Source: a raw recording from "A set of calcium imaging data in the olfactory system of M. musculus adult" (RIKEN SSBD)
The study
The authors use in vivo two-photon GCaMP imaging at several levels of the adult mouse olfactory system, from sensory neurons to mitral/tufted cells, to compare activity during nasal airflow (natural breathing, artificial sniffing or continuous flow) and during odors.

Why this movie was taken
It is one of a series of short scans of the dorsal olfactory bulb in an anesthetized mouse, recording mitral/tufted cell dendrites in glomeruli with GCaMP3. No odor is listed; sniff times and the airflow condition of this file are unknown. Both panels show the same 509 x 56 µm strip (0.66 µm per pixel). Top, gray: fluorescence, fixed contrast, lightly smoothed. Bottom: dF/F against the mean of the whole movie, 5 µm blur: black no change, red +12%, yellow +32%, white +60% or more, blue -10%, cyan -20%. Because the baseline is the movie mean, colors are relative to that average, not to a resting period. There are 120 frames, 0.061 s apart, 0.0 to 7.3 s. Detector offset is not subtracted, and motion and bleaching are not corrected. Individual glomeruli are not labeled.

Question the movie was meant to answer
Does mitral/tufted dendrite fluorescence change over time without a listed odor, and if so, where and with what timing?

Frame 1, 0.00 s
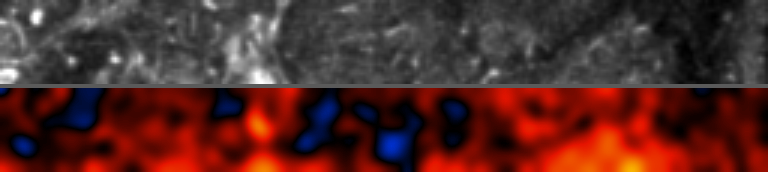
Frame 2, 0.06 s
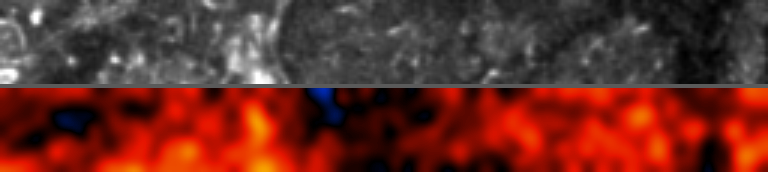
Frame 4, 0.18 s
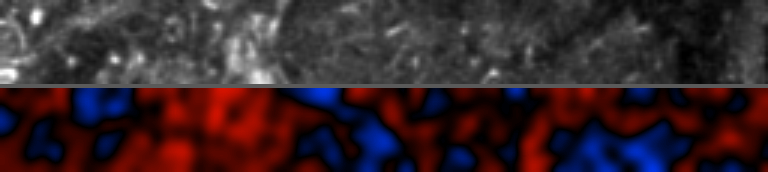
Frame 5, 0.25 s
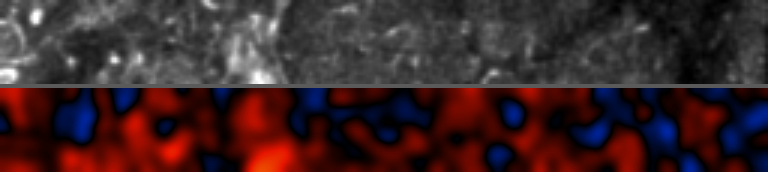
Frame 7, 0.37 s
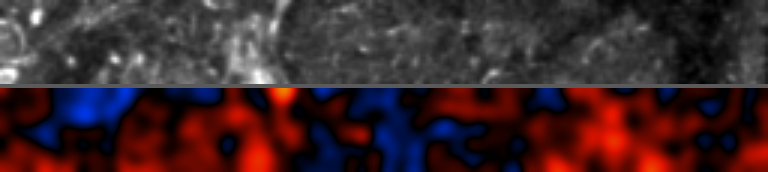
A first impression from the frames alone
One glomerulus-sized territory keeps a few-hertz rhythm without a listed odor. Seen: whole-territory highs and lows alternate throughout, including clear highs at 0.37, 3.31, 5.46 and 6.87 s and lows at 1.66, 3.13, 4.54 and 6.01 s; the earlier notes measured about 2.8 Hz. The changes fill a rounded unit while the large central neuropil carries little of this rhythm. Known: anesthetized breathing falls in this range and airflow can drive sensory neurons. Inference: sniff-paced glutamate input to one strongly airflow-sensitive glomerulus is likely, but breath-locked movement in depth could also differ between sites.

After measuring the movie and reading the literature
Several smell-center patches pulse without listed odor
In one anesthetized mouse recording with no odor listed, a rounded patch of the smell center brightens and dims about 2.8 times a second, probably with breathing, while two other patches follow about 55-80 thousandths of a second later and a large middle patch hardly changes.

First, what is missing: no respiration trace, no calcium-insensitive channel and no airflow or receptor manipulation exist in these files. The cause of the rhythm cannot be tested here.

The beat itself is real. In the rounded neuropil beside the dark gap, M/T dendrite fluorescence rises and falls throughout, with 20 peaks 0.361 +/- 0.027 s apart; 8 of 8 named highs and lows lie on it. A 2.77 Hz sinusoid of 9.5% dF/F explains 77% of detrended variance, well beyond autocorrelated noise. The large central neuropil carries only 0.9%.

It is not one glomerulus. The rhythm is significant in 22 of 32 tiles of this field; the right edge reaches 8.4% and the neuropil at x 475-540 reaches 5.2%. Each peaks after the territory in 20 of 21 cycles, by a median 75 and 55 ms, and the delay persists when the same rows are compared. Phase steps across the dark gap, but over all tiles it runs continuously from 18 to 144 degrees, so separate glomerular classes are not shown. In three other fields 21, 14 and 4 of 32 tiles are rhythmic at 2.8-2.9 Hz.

Could movement or processing produce it? Averaging and 5 um blur can widen borders and mix phases, and the movie-mean baseline sets the zero, but neither creates a 2.77 Hz beat; both panels agree (r = 0.995). This encoded movie was not compared with raw scans. Against activity: the field shifts at the same frequency, its shift statistically explains 13-35% of the territory's variance, template match varies slightly, and the dimmest pixels scale less (0.069 versus about 0.10). For activity: in-plane displacement predicts only 0.06%, 98% of territory pixels rise together, contrast scales with fluorescence, and just 55 of 17,747 rhythmic pixels fall in opposite phase. Combined tilt and depth motion remains possible.

The best reading is breath-paced calcium activity with regional strength and timing (about 85%). Breathing is inferred from the 2-4 Hz range in anesthetized rodents. Mechanosensory glutamate drive is untested; ambient odor sampled by each breath would look the same.

Nearest opened paper: PMC7378796 reports odorless breath-locking of sensory terminals and M/T cells with differing phases; PMC6597857 and PMC8059884 report related inhalation-linked responses. The likely source, Iwata et al. 2017 (inferred), was not opened. Only the description of this strip is left as new.

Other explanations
1. Breath-locked motion as main cause: about 12%. For: the field's x-shift has the same rhythm (R2 0.32-0.37); x,y shift measured outside the territory statistically explains 13% of its variance, 35% with +/-1 frame lags; 22 of 32 tiles share the beat; template match varies slightly with it (0.011, R2 0.26), which brightness-dependent noise could also give. A shared clock predicts such correlation either way. Against: measured in-plane displacement predicts only 0.06% dF/F versus 9.5%; contrast scales with F; central neuropil is flat; only 55 of 17,747 rhythmic pixels lie over 90 deg from the mean phase, and one signed mode does not fit (62/38% split). Tilt plus depth motion could give several phases and is not excluded.
2. Blood-volume or field-wide gain change: about 3%; 0.9% beside 9.5%, and unequal phases, argue against it.
3. Ambient odor sampled at each breath instead of mechanical airflow as the sensory trigger: about 25%; not separable here.
4. Bulbar rhythm not tied to breathing: about 8%; not separable without respiration.
5. Noise, bleaching, spliced frames: rejected.
Percentages for 3 concern the trigger and overlap the best explanation.

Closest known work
Nearest opened: PMC7378796 (passages): two-photon GCaMP6f and patch recordings; OSN terminals and M/T cells lock to breathing without odor in anesthetized mice, with differing preferred phases. Same: state, no odor, rhythm, phase diversity. Differs: respiration recorded, GCaMP6f, different fields. What is left as new: only the description of this strip.
PMC6597857 (opened, passages): clean-air inhalation patterned activity in all bulb cell types, under 10% of cells. Differs: 0.25 Hz artificial inhalation, GCaMP6f/jRGECO1a.
PMC8059884 (opened, passages): diverse inhalation-linked glutamate timing onto M/T tufts across glomeruli. Differs: mostly odor-driven, glutamate reporter.
PMC8007577 (opened; only a bibliography passage returned; its abstract, a check, attributes respiration-locked activity mainly to OSN mechanosensitivity): LFP, not imaging.
Iwata et al. 2017: no PMC id found, not opened.

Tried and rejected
Rejected: rigid in-plane shift (predicts 0.06%); simple defocus (contrast/F 1.3%, R2 0.03); single signed motion mode; scan delay across rows (same-row lags persist); bleaching (cubic detrend); autocorrelated noise; 'one glomerulus only' (22 of 32 tiles rhythmic). Not rejected: multi-mode tilt/depth motion, ambient odor, bulbar rhythm. The left elongated structure's slow swings are a different signal (2.77 Hz R2 0.02). A check failed on a library argument and was replaced by least-squares shifts.

